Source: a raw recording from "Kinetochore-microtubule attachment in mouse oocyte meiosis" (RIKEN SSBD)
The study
The authors ask how the stability of attachments between kinetochores (the chromosome sites that bind microtubules) and microtubules is regulated in time and space during meiosis I in mouse oocytes, considering bivalent stretching, Aurora B/C kinases and the phosphatase PP2A.

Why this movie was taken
It is one recording of a set in which oocytes express different PP2A regulatory subunits (B56, B55 or PR72) fused to three mEGFPs, apparently to compare where each lies during meiosis. This oocyte expresses B56, according to the folder name. Left panel: fluorescence, green 3mEGFP-B56 and magenta H2B-mCherry (chromosomes), a maximum projection of 17 confocal planes 1.5 µm apart. Right panel: transmitted light, middle plane only. There are 66 frames about 15 min apart, from 0 to 976 min; the field is 30 µm, at 0.068 µm per pixel. The stage at the first frame is not recorded, and no drug treatment is mentioned. Jumps of the whole field are probably microscope re-centring. Images are smoothed, gamma 0.8, with one fixed contrast per channel for this movie, so a weak channel may show mostly background; bleaching is uncorrected. The recording was not selected for what it shows.

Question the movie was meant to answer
Where is the B56 fusion relative to the chromosomes, and does its distribution or intensity change over time?

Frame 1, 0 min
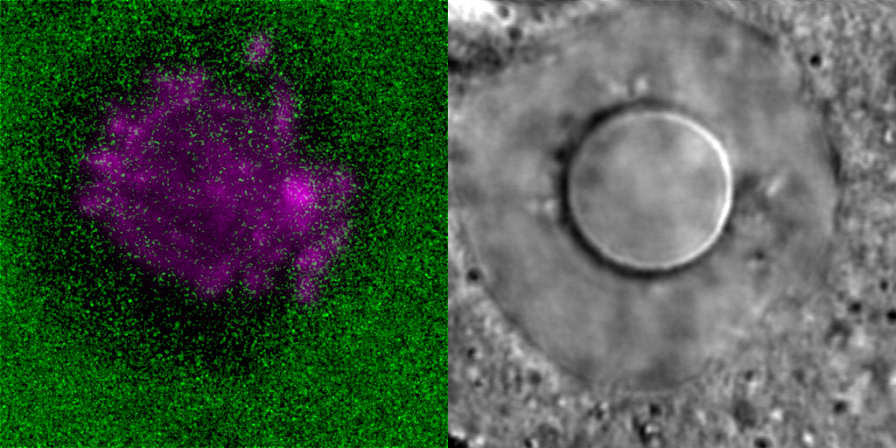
A mouse oocyte is still in prophase I arrest, with its nucleus, the germinal vesicle, intact. Transmitted light shows a smooth nucleus about 25 µm across, sharply bounded from granular cytoplasm and holding one nucleolus about 11 µm wide. H2B-mCherry marks chromatin gathered over and around that nucleolus in clumps and strands, much like the "surrounded nucleolus" arrangement of fully grown oocytes; the brightest clump beside it is probably clustered pericentromeric heterochromatin. Individual bivalents are not yet resolved.

When arrest lifts, Cdk1 activation normally breaks down the nuclear envelope, chromosomes condense, and microtubules build a spindle without centrosomes. Kinetochores then capture microtubules and the bivalents are stretched. Aurora B/C phosphorylation destabilises these attachments, and PP2A opposes it. B56 is a regulatory subunit that directs PP2A to its targets, and in other work it is recruited to kinetochores and centromeres, through BubR1 and shugoshin. The experiment asks whether this fusion gathers on the chromosomes, and when.

For now 3mEGFP-B56 lies in the cytoplasm and is largely kept out of the nucleus, which appears as a dark zone around the chromatin. Faint grains over the chromatin look like noise or projected cytoplasm, so there is no convincing chromosomal B56. The envelope therefore still separates this phosphatase subunit from its potential kinetochore targets.

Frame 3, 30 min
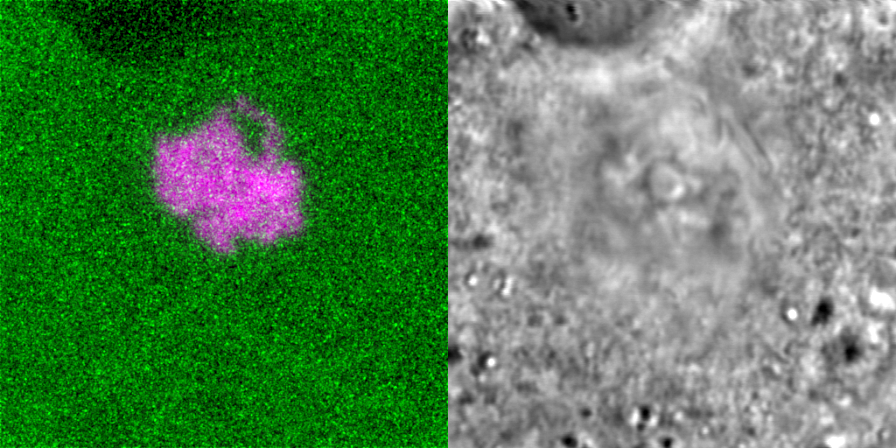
The oocyte has left prophase arrest: germinal vesicle breakdown falls between 15 and 30 min. At 15 min the nucleus and its nucleolus were still whole and B56 was still excluded, although the chromatin was already gathering at its brightest clump. By 30 min the smooth nuclear outline and the large nucleolus are gone. Only a less granular zone with a few curved lines remains around the chromosomes, perhaps folded envelope remnants. Rising Cdk1 activity, which disassembles lamina, pores and nucleolus in other work, is the likely driver.

The chromatin has drawn together into a brighter mass about 10 µm across, with one loop projecting from it. Both condensation and collapse of its nucleolar support probably contribute, and individual bivalents are still unresolved.

3mEGFP-B56 now fills the former nuclear space, so PP2A-B56 can reach the chromosomes. Over them its signal looks grainy and roughly level with the cytoplasm, without distinct foci: access is shown, recruitment to kinetochores is not.

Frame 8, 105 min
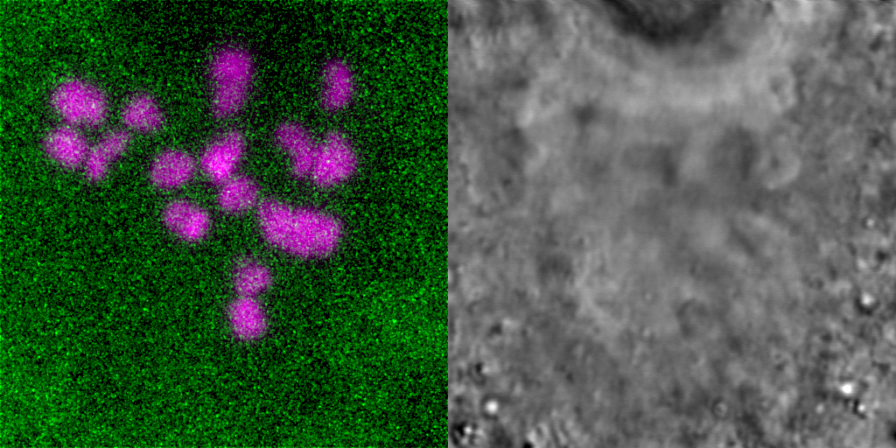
The oocyte has moved into early prometaphase I: its chromatin has resolved into compact bodies, mostly single bivalents, which have dispersed. The mass was already lobed at 45 min, most bodies had pulled apart by 60-75 min, and rearrangement then slowed. By 105 min about 15 bodies spread over roughly 20 µm; mouse oocytes have 20 bivalents, so some must overlap or lie outside the stack. Condensin-driven compaction probably individualises them, while growing microtubules push them outward, as on the microtubule ball described in other oocytes. The widening granule-poor zone fits such an assembly, though microtubules are unlabelled. No belt or metaphase plate has formed.

3mEGFP-B56 has dimmed across the cytoplasm, mainly between 30 and 60 min. The transmitted-light image darkens in step, so weaker illumination probably explains much of this; bleaching, mixing with the B56-poor nucleoplasm or protein loss could add to it. The signal is weakest among the chromosomes nearest the large round inclusion, which excludes B56 and perhaps shadows its surroundings. Scattered grains over the bivalents form no persistent paired foci, so kinetochore recruitment remains undetected.

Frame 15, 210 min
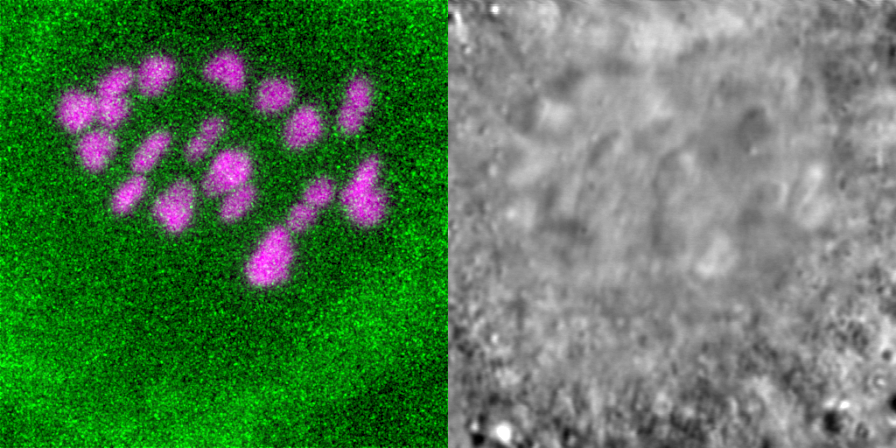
The bivalents remain in prometaphase I, rearranging without congressing to a plate. Between 120 and 150 min they cleared the middle of the group and outlined an open loop and arc. By 180 min they formed a broad band about 22 by 13 µm, which loosened again by 210 min into about 17 resolved bodies. Bivalents lying on the surface of a microtubule mass would look like this in projection; a prometaphase belt, known from other mouse oocytes, is possible but not established.

Several bivalents are now slim, bilobed and tilted the same way, which may mark early stretching by kinetochore-bound microtubules, though a turned bivalent could look similar.

3mEGFP-B56 looks brighter in the outer cytoplasm, but it has gone up and down rather than steadily rising: bright at 135 min, dim at 165 min, bright again at 210 min. The transmitted-light image does the same, so changing illumination is the likely cause and no protein synthesis needs to be invoked. B56 stays weaker in the granule-poor zone around the bivalents, perhaps because the growing spindle excludes it. Over the chromosomes it is no higher than beside them, even where H2B-mCherry is at its brightest.

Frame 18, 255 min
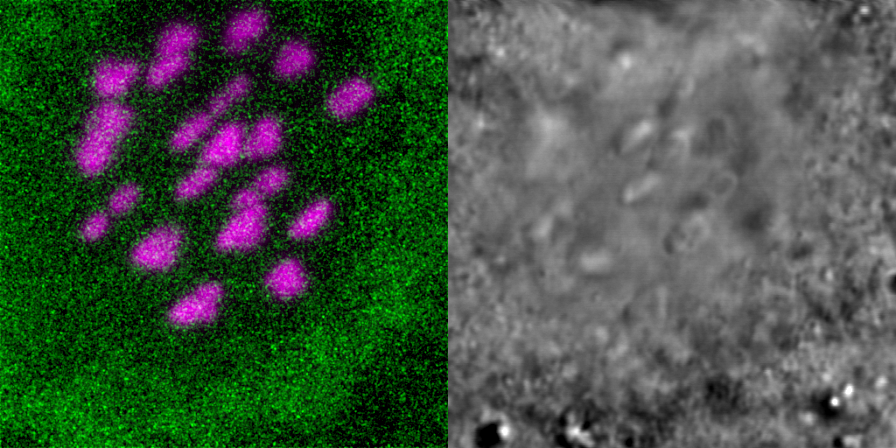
The oocyte is probably turning its microtubule mass into a bipolar spindle, because the bivalents are coming to share one axis. Over 225-240 min the band opened into a rounder group about 20 µm across, which argues against a maturing belt or plate. By 255 min many bivalents are elongated and tilted alike, with slim ones lined up in the middle. This strengthens the earlier reading of stretching, probably by kinetochore-bound microtubules pulling homologs toward opposite poles. At the edge of the group, a compact body has become two small lobes about 3 µm apart along that axis, perhaps one strongly stretched bivalent. Congression still lags, with bivalents scattered along the axis as well as across it.

3mEGFP-B56 has dimmed, most clearly around the chromosomes between 240 and 255 min, while the outer cytoplasm stays brighter. Transmitted light fell over the same interval, so the dimming is probably mostly illumination; the standing contrast between outer cytoplasm and chromosome region is better explained by the growing spindle excluding B56. Even against this darker background no B56 foci appear on the bivalents, so kinetochore enrichment, if present, is below detection here.

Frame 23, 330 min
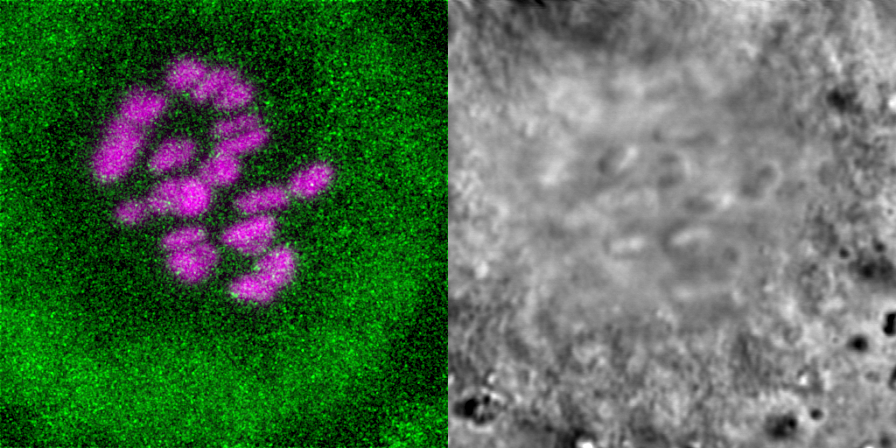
The bivalents are congressing: the spindle is probably gathering them toward its equator, though no tight metaphase plate has formed. Outlying bivalents drew inward from 270 min, shrinking the group from about 20 µm to 16-17 µm across. By 300-315 min they formed a broad, oblique band, with most slim bivalents pointing across it, as expected if homologs are pulled toward opposite poles. The widely separated pair of lobes also seems to have moved inward as one unit, supporting a single stretched bivalent. By 330 min the shared tilt has turned by roughly 20-30°, perhaps because the spindle rotated, and one end of the group has opened into a loop, so alignment remains unstable.

3mEGFP-B56 now outlines a clearer depleted zone around the chromosomes, probably where the spindle excludes cytoplasm. A field-wide drop at 300 min recovered by 315 min, so it was probably optical rather than protein loss. Grains overlie some bivalents, but none persist as paired kinetochore foci.

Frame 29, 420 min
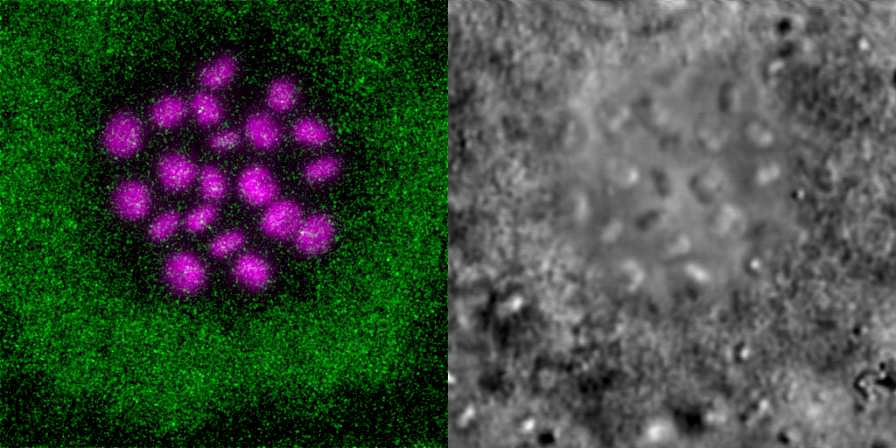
The spindle has probably turned end-on to us, so the bivalents are now seen along their stretch axis. From 345 to 375 min the slim, tilted bivalents shortened together into rounder bodies while largely keeping their neighbours. Such coordinated foreshortening fits rotation better than each bivalent losing tension separately. By 420 min all 20 expected bivalents can be counted, spread across a disc about 16 µm wide. They have kept nearly the same places since 390 min, suggesting stable attachments in a late prometaphase or metaphase I plate seen face-on; the projection hides how tightly they align in depth.

3mEGFP-B56 now becomes enriched on the bivalents. Averaged over all of them, a central peak stands clear of the gaps from 390 min and strengthens by 420 min. It is only about 1 µm across, narrower than the H2B-mCherry signal, and was absent at 135-210 min when H2B was at least as bright, so bleed-through does not explain it. In an end-on view kinetochores and centromeres would project there, and BubR1-bound PP2A-B56 is reported to accumulate at kinetochores toward metaphase I [PMC7072534]; the turn itself may also help by stacking weak signals. Single foci are too noisy to resolve as pairs. The cytoplasm looks dimmer at 420 min, but transmitted light fell too.

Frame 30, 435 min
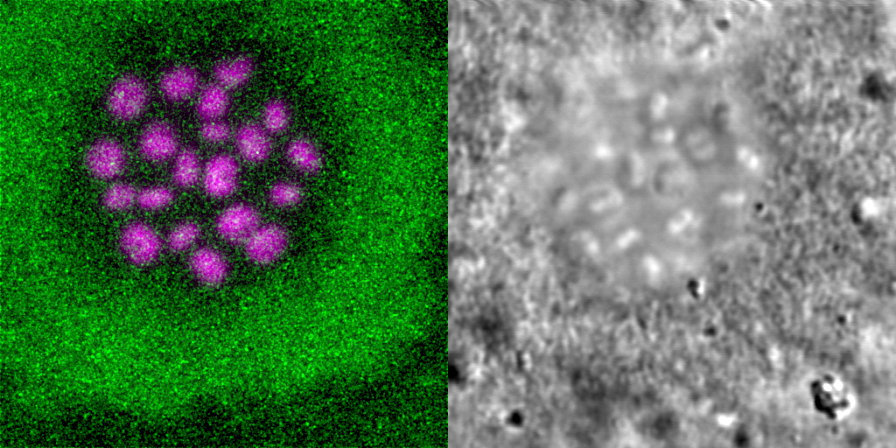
The bivalents have turned together about the line of sight, which is probably the spindle axis, by roughly 20°. All 20 can still be matched to their earlier positions: bodies on opposite sides of the disc moved in opposite directions while nearly all neighbours stayed together. Such a coordinated turn fits an assembly held by stable attachments better than independent movement. Whether the spindle twisted within the cytoplasm or the whole oocyte rolled cannot be settled. Many bivalents are visible at once in the single transmitted-light plane, some ring-like, modestly supporting a plate seen face-on. No homologs have visibly separated.

3mEGFP-B56 recovers in the outer cytoplasm and between the bivalents as transmitted light also brightens, so the dimness at 420 min was probably illumination rather than bleaching or protein loss. The depleted zone persists. Within it the bivalents carry more B56 than the gaps beside them, with the excess gathered at their centres, as expected for a centromere or kinetochore pool seen end-on. Bright points are noisy and do not repeat reliably on the same bivalents, so the enrichment is clear only for the set as a whole.

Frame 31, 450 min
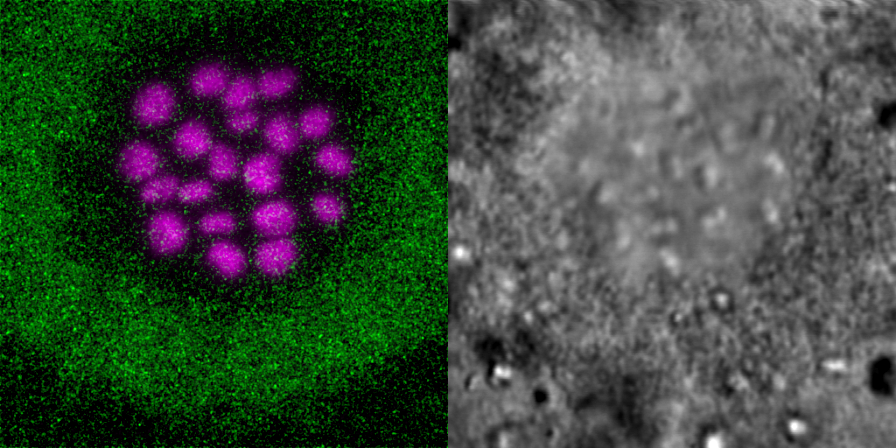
The oocyte is still holding its bivalents in a stable metaphase-like array, with no sign of homologs separating. All 20 can be matched to their 435 min positions. After allowing for a common displacement of about 2 µm, which could be spindle drift or re-centring, most have kept their neighbours, so the kinetochore attachments are probably holding. The earlier turn has slowed to no more than a few degrees. The main local change is at the edge of the disc, where two touching bivalents have slid apart slightly, perhaps through small independent adjustments on the spindle.

3mEGFP-B56 has dimmed again in the cytoplasm and most strongly between the bivalents, while H2B-mCherry has barely changed. Transmitted light dims in step, so this is probably illumination rather than protein loss. The B56-poor zone moved with the chromosomes, supporting exclusion by the spindle. Against this near-dark background a weak excess of B56 still sits at the centres of the bivalents, so the chromosomal pool probably persists; separate kinetochore foci are not resolved.

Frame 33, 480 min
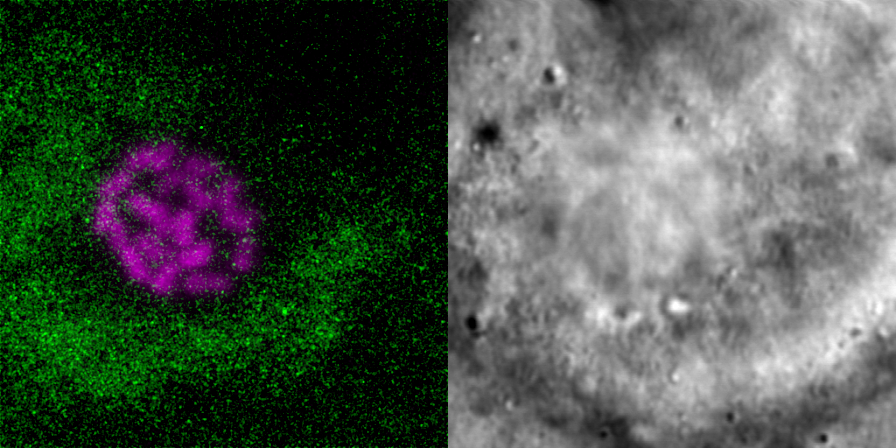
The oocyte has probably entered anaphase I, with homologs being drawn toward opposite poles along our line of sight. The stable array was lost by 465 min, when only some chromosome bodies stayed bright, several slim and others faint, and the total projected H2B-mCherry signal had halved, as if one set had left the imaged depth. By 480 min the chromatin has packed into a ring-like rosette about 11 µm across, down from 16 µm, with elongated bodies pressed around small gaps. Convergence toward a pole would produce this in an end-on view. About 7.5 h after germinal vesicle breakdown also suits anaphase I in mouse oocytes. However, two separating groups are not resolved, so spindle movement in depth with plate compaction remains possible, and no polar body is identifiable.

3mEGFP-B56 is now lower over the chromosomes than around them: the central excess seen on the bivalents up to 450 min has disappeared. Release at anaphase would explain this, and shugoshin-2, which recruits PP2A, is reported to leave pericentromeres at meiosis I exit [PMC12436617]. The cytoplasm is also dimmer and patchier without a matching fall in transmitted light, so a depth shift may contribute and protein loss cannot be read from it.

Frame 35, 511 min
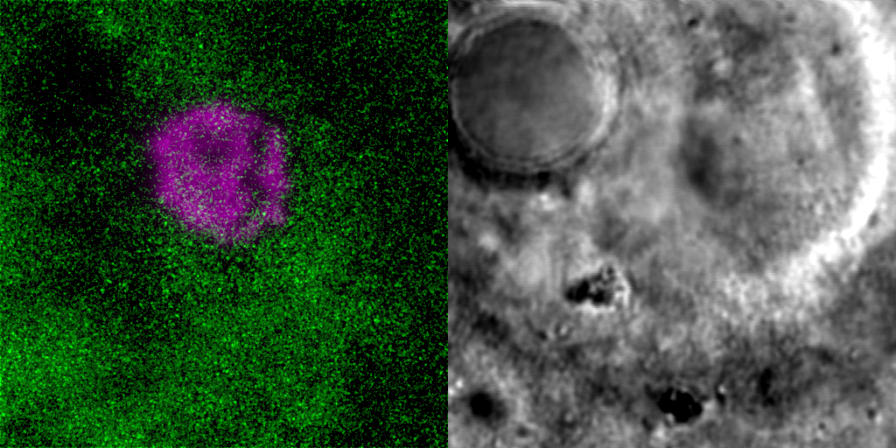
The oocyte is probably progressing through anaphase or telophase I, with one set of homologs clustering near a spindle pole. The chromatin packed further by 496 min, from an 11 µm rosette into a nearly continuous disc about 9 µm across with a dimmer centre, and by 511 min its size had changed little. Individual chromosomes have merged, and only a narrow gap sets off a strip along one side. This compaction strengthens the anaphase reading, but a partner set is still not resolved: it could be overlapping in projection or outside the stack. A rounded outline beside the chromatin may be a polar body bulging from the cortex, though the focal plane has changed too much to be sure.

3mEGFP-B56 now comes closer to the chromatin and fills more of the cytoplasm. Spindle shrinkage could let it in, but a depth shift would do the same. The large inclusion, back in view, again excludes it. Grains over the chromatin have increased along with their surroundings and form no distinct foci.

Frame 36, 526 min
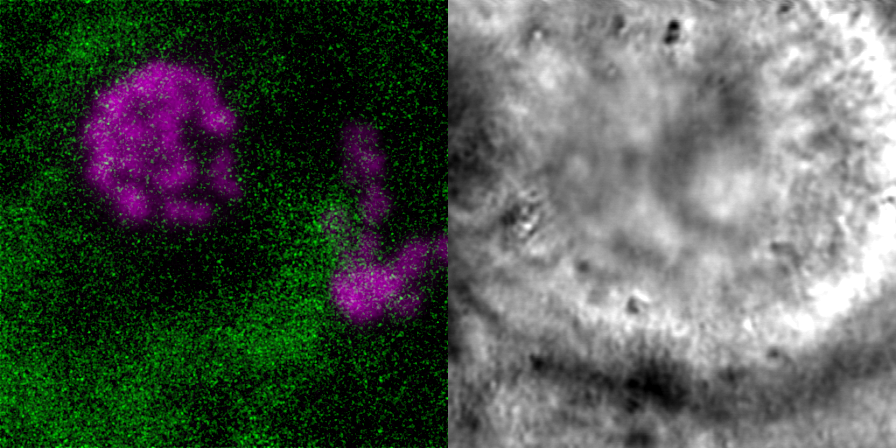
Homolog segregation has become much clearer: the oocyte now shows two well-separated chromatin groups, the strongest evidence yet that anaphase I took place. One is the familiar disc. The other, about 17 µm away and partly outside the field, is a dense lump with two arms and is probably the missing partner set. It was not visible at 511 min, so it more likely entered the imaged depth as the division axis or oocyte turned than travelled this far in 15 min. It lies near the rim of the rounded outline, but no cleavage boundary is clear, so which group belongs to the polar body is unresolved. No chromatin bridge joins them.

The disc has loosened to about 11 µm, with separate lobes along one edge. Its chromosomes may be spreading before meiosis II, though tilt could contribute.

3mEGFP-B56 remains cytoplasmic, weak beside the disc and stronger alongside the second group. Neither group carries distinct foci.

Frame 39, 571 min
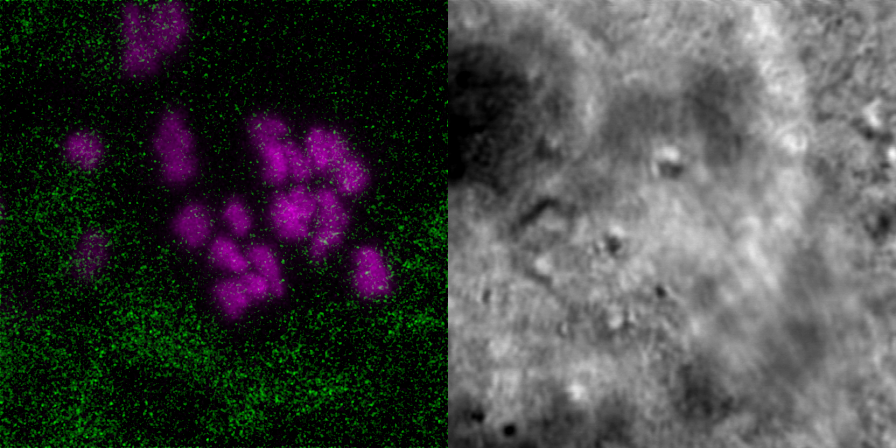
The oocyte is probably moving from telophase I into prometaphase II, with its chromosomes separating from one another without decondensing into a nucleus. The compact disc opened into rods and lobes by 541 min, and by 556 min condensed bodies were scattered over about 20 µm around a still-merged core. By 571 min that core has largely resolved too, leaving short, often bilobed bodies that could be dyads. Microtubules reorganising for meiosis II probably push them apart, but no new plate is visible.

The second group left view at 541 min. An armed cluster reappears at 556 min near the scattered chromosomes and could be the same group, but its path is broken. With no clear cleavage boundary, failed polar body separation and mixing of both sets remain possible, so the 526 min identification of a partner set should stay provisional.

3mEGFP-B56 remains cytoplasmic and excluded from a broad zone around the chromosomes. Their scattered grains match background, so recruitment is still undetected despite better-resolved bodies.

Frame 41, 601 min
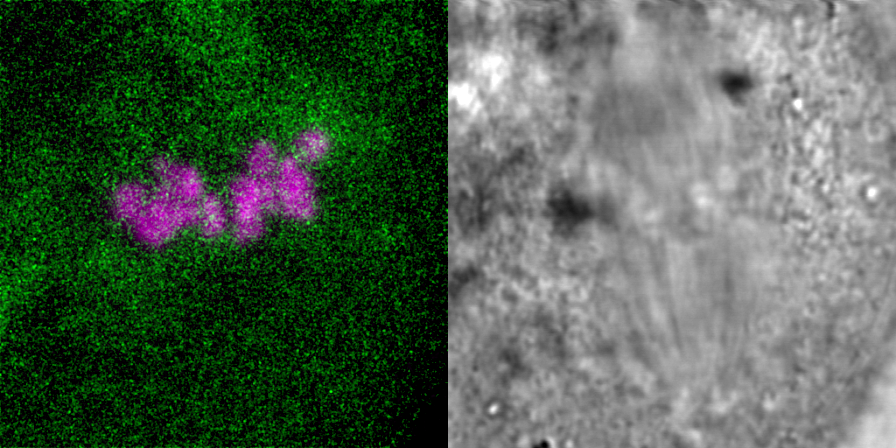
The oocyte now has a bipolar spindle with its chromosomes on the equator, seen from the side. Transmitted light directly shows long fibres converging away from both faces of the chromatin, over roughly 20-25 µm, with organelles kept outside. By 586 min most of the scattered chromosomes lay in a band across these fibres, with one about 5 µm off it; by 601 min that body is no longer separate and the plate is about 15 µm long. Congression by motors and kinetochore microtubules is likely, but 15 min is fast, so turning of the spindle probably contributed.

A new plate about 2 h after the chromatin packed and two groups appeared is what metaphase II would look like, and that is the more likely reading. No polar body is identifiable and the second chromatin group is out of view, so prolonged or reassembled meiosis I is not excluded.

3mEGFP-B56 brightens at 601 min, which bleaching cannot explain; transmitted light brightens too, so stronger illumination accounts for part of it, and less shadowing by the inclusion may add. B56 over the chromosomes is level with the cytoplasm beside them, so the grains there show no enrichment at this stage.

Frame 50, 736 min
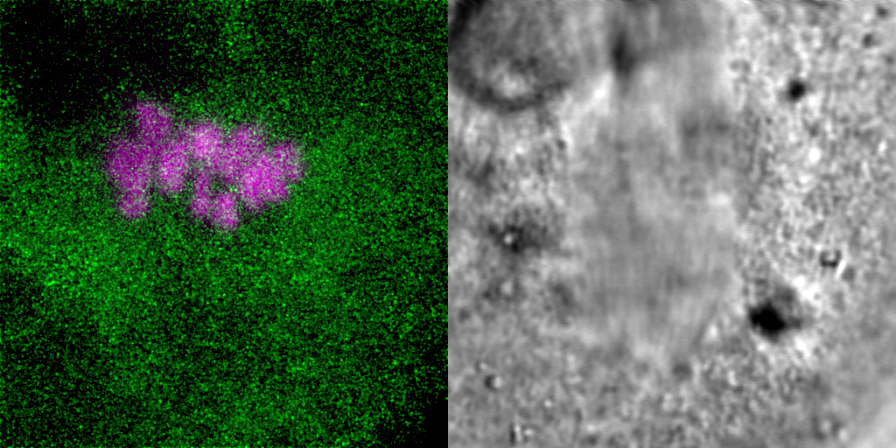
The oocyte is holding a bipolar metaphase spindle: for about 135 min its chromosomes have stayed near the equator without splitting into two sets. Fibres remain visible on at least the poleward side facing the nearby cortex. The plate, about 13-15 µm long, was fairly compact at 631 min but had single bodies protruding on either side at 661-721 min. These are probably small adjustments by kinetochore microtubules, though its tilt swung by about 25° and turning could expose different bodies. Such a hold fits metaphase II arrest, maintained in other work by Emi2 inhibiting the APC/C. Metaphase I delayed by the spindle checkpoint would look similar, and no polar body is identifiable.

3mEGFP-B56 dimmed at 661-691 min and recovered by 736 min, in step with transmitted light, so changing illumination is the likely cause rather than lasting loss or bleaching. Signal now overlies much of the lower half-spindle, perhaps from cytoplasm in other planes. B56 over the plate exceeds the dark upper side but by 721-736 min is about level with the lower side, so the grains there may be part of this gradient and enrichment on the chromosomes is possible but not established.

